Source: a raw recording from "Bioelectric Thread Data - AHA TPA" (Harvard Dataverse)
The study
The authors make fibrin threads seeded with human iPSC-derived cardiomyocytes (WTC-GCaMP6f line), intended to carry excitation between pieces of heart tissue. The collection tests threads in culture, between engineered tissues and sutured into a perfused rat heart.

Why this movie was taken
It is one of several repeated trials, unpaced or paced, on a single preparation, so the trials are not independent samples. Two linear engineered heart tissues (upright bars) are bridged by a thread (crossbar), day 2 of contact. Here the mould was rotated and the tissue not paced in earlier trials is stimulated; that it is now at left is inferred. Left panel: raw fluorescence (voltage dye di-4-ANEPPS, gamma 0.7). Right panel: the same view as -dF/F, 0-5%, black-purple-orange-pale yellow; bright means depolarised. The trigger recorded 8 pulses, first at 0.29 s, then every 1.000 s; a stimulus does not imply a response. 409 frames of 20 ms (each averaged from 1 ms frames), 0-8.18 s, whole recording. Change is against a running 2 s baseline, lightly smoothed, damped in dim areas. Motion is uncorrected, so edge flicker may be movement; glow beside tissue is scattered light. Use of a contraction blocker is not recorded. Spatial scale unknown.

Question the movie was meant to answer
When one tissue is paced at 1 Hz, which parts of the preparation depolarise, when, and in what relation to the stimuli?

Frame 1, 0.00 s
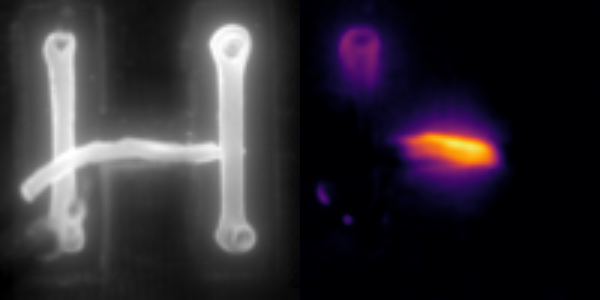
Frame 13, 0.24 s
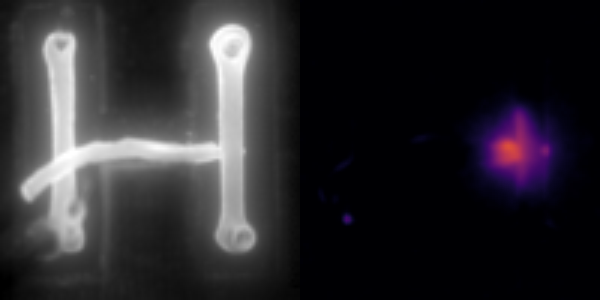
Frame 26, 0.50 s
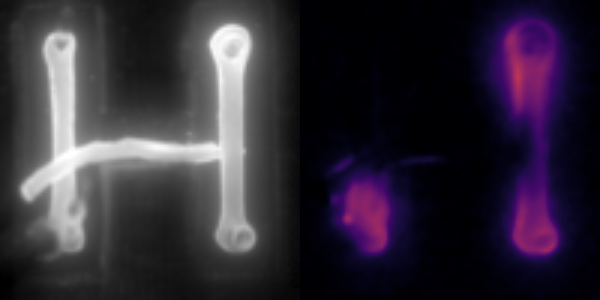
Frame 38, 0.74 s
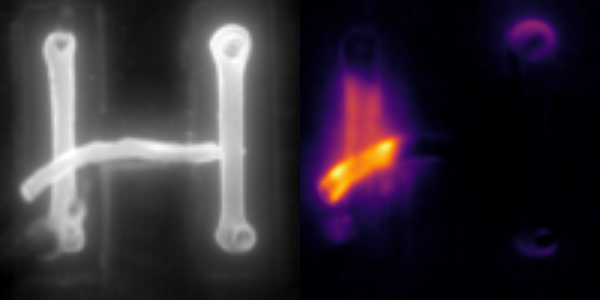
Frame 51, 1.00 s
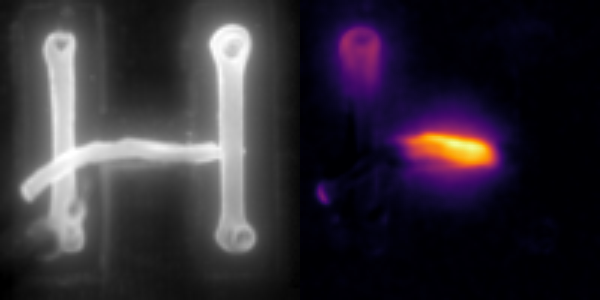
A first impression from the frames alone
The thread's own stub fires before the strip that separates it from the bridge, and the strip joins about 0.1 s later on each completed beat. Seen: the depolarised bridge ends sharply at the strip's near edge, a small spot lights on the far side while the strip between stays dark (1.16, 4.19 and 7.24 s), and only then does the strip spread the beat from its near edge. Inference: the thread's cells continue across the strip as an uninterrupted cable, while thread-to-strip transfer is the slow step. Established: a small strand driving a large tissue can show source-sink delay. Sparse new gap junctions would look the same. The delay repeats without failure, so it looks like a fixed property of the contact rather than fatigue.

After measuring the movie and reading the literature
Thread's far tip obeys thread, not touching tissue
In one lab-grown preparation, the tip of a living thread that pokes out beyond a strip of heart tissue fired in step with the thread and not with the tissue it touches, whichever way the beat travelled, and passing the beat from tissue to thread cost extra time that grew when beats came closer together.

The strongest part of the finding holds, but two parts do not. The near side of the strip does not wait for the stub: its upper edge fires within -4 to +13 ms of it on 19 of 19 beats, under one 20 ms frame, and its wave traces back to a launch before the stub on most beats. And an unbroken path under the strip was not seen; only a graded glow shows there.

What is seen: the thread meets the right strip on its left face, and a small bump sits in line with it on the opposite edge. In the main movie the bump fires about 87 ms after the bridge end and 117-137 ms before the strip edge beside it, on 7 of 7 beats. Extending the bridge's velocity across the strip predicts its timing to well within a frame on 19 of 19 beats in three trials. Tested per beat in the raw panel, the bump's step exceeds four control sites on the same edge on 36 of 36 beats in six movies. Motion is at most 0.02 pixel in the main movie. Frame averaging and smoothing could blur order by about a frame, not produce these lags.

The opposite direction is the key test. In 043 the strip bearing the stub is paced. Strip beside the stub then fires about 180-300 ms before the stub's sharp upstroke, which follows the thread's near end by 20-40 ms on 7 of 7 beats. That lag is shorter than simple conduction from the bridge end, and fits only if the thread is excited just inside the strip's near edge.

Transfer is a separate slow step from strip to thread: 188-203 ms at 1 Hz (8/8 beats), 120-127 ms at 0.5 Hz (4/4), and, within one unpaced movie, 171-176 ms after about 1 s (2/2) but 86-93 ms after long pauses (3/3). Velocities in thread and strip change little. From thread to strip it is shorter, 34-94 ms, and could be spread through the strip's depth. Source-sink mismatch alone predicts the opposite asymmetry, but trials, orientation and paced tissue differ.

The cause is untested: sparse junctions, a fibroblast-rich interface and slow recovery of the thread end all remain. The record reports only that excitation crosses; no paper was found. The nearest opened paper maps insulated Purkinje fibres running past muscle with 3-8 ms junction delays (PMC10154624). What is left as new is a thread stub that separates conduction from transfer, in one preparation.

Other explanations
1. Source-sink mismatch as main cause (first reader's lead). It predicts thread-to-strip to be slower; at matched 1 Hz that direction took 34-94 ms (18 and 19 valid fits) and strip-to-thread 188-203 ms (8 beats). Confound: different trials, rotated mould, other tissue paced. 0.15 as dominant cause. 
2. Sparse new gap junctions, or a fibroblast- or matrix-rich interface: fits delay in both directions and lengthening at short intervals. No stain available; the two cannot be told apart. 0.6. 
3. Depth: thread on the hidden face, imaged face late by spread through the strip (transverse about 0.06 px/ms, inferred). Could alone explain the forward delay (0.35); does not explain the interval-dependent reverse delay. 
4. Motion: 0.02. 
5. Scattered or piped bridge light: 0.02, lag and control rows exclude it. 
6. Stub is strip outgrowth fired by deep strip: 0.07, it ignores adjacent strip for about 200 ms in 043. 
7. Refractory thread end at 1 Hz rather than weak coupling: could add to the interval dependence; not excluded, 0.25 as a contributor.

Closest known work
Nearest: PMC10154624 (opened, passages): rabbit optical mapping; insulated Purkinje fibres conduct along papillary muscle, then muscle fires after junction delays of 3-8 ms, with double upstrokes in single pixels; atrium-to-AV-node step delay grows with rate. Same: cable runs past muscle, slow rate-dependent junction steps. Differs: native tissue, no synthetic thread. 
PMC5929561 (opened, passages): 102 ms step delay and double depolarisation across a fibroblast spheroid against 6 ms across myocytes. Differs: delay lies across a fibroblast volume. 
PMC6004416 (opened, passages): cardiomyocytes on fibrin microthreads conduct 3.7-24 cm/s. Differs: thread alone, no tissue contact. 
PMC6610482 (opened, passages): hiPSC narrow-to-wide layers, delay and block at fast pacing. Differs: monolayer, no stub. 
PMC12089142 (abstract only): Purkinje-muscle junctions and uncoupling. 
Left as new: a distal stub of an engineered thread separating thread conduction from transfer, both directions, in one preparation.

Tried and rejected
Went against the reading: near strip edge is not later than the stub by a resolvable amount; strip launch is extrapolated to before the stub; reverse stub lag is too short for uniform conduction from the bridge end; hidden segment shows no moving front. 
Rejected: motion, scattered or guided light. No far-edge wave centred on the stub was seen; the far edge below fires nearly together over rows 54-62. 
Not used: strip times on the thread axis (cols 73-77), dominated by bridge glow; lower near-edge row 54, contaminated. My first estimate of reverse delay (160 and 95 ms, averaged edges) was replaced by junction fits. 052 had only five bridge upstrokes for eight pulses and one failed upper fit; 035 has 30 ms frames, clips at 5 % and had one failed fit. 
Processing: 20 ms averaging, running baseline and smoothing could blur order by about a frame but not create lags of 87-300 ms; the stub step was also found per beat in the raw panel, which is not baseline-corrected. The 6 ms agreement uses sub-frame interpolation. 
Not possible: 1 kHz frames, faster pacing, connexin stain, depth imaging.

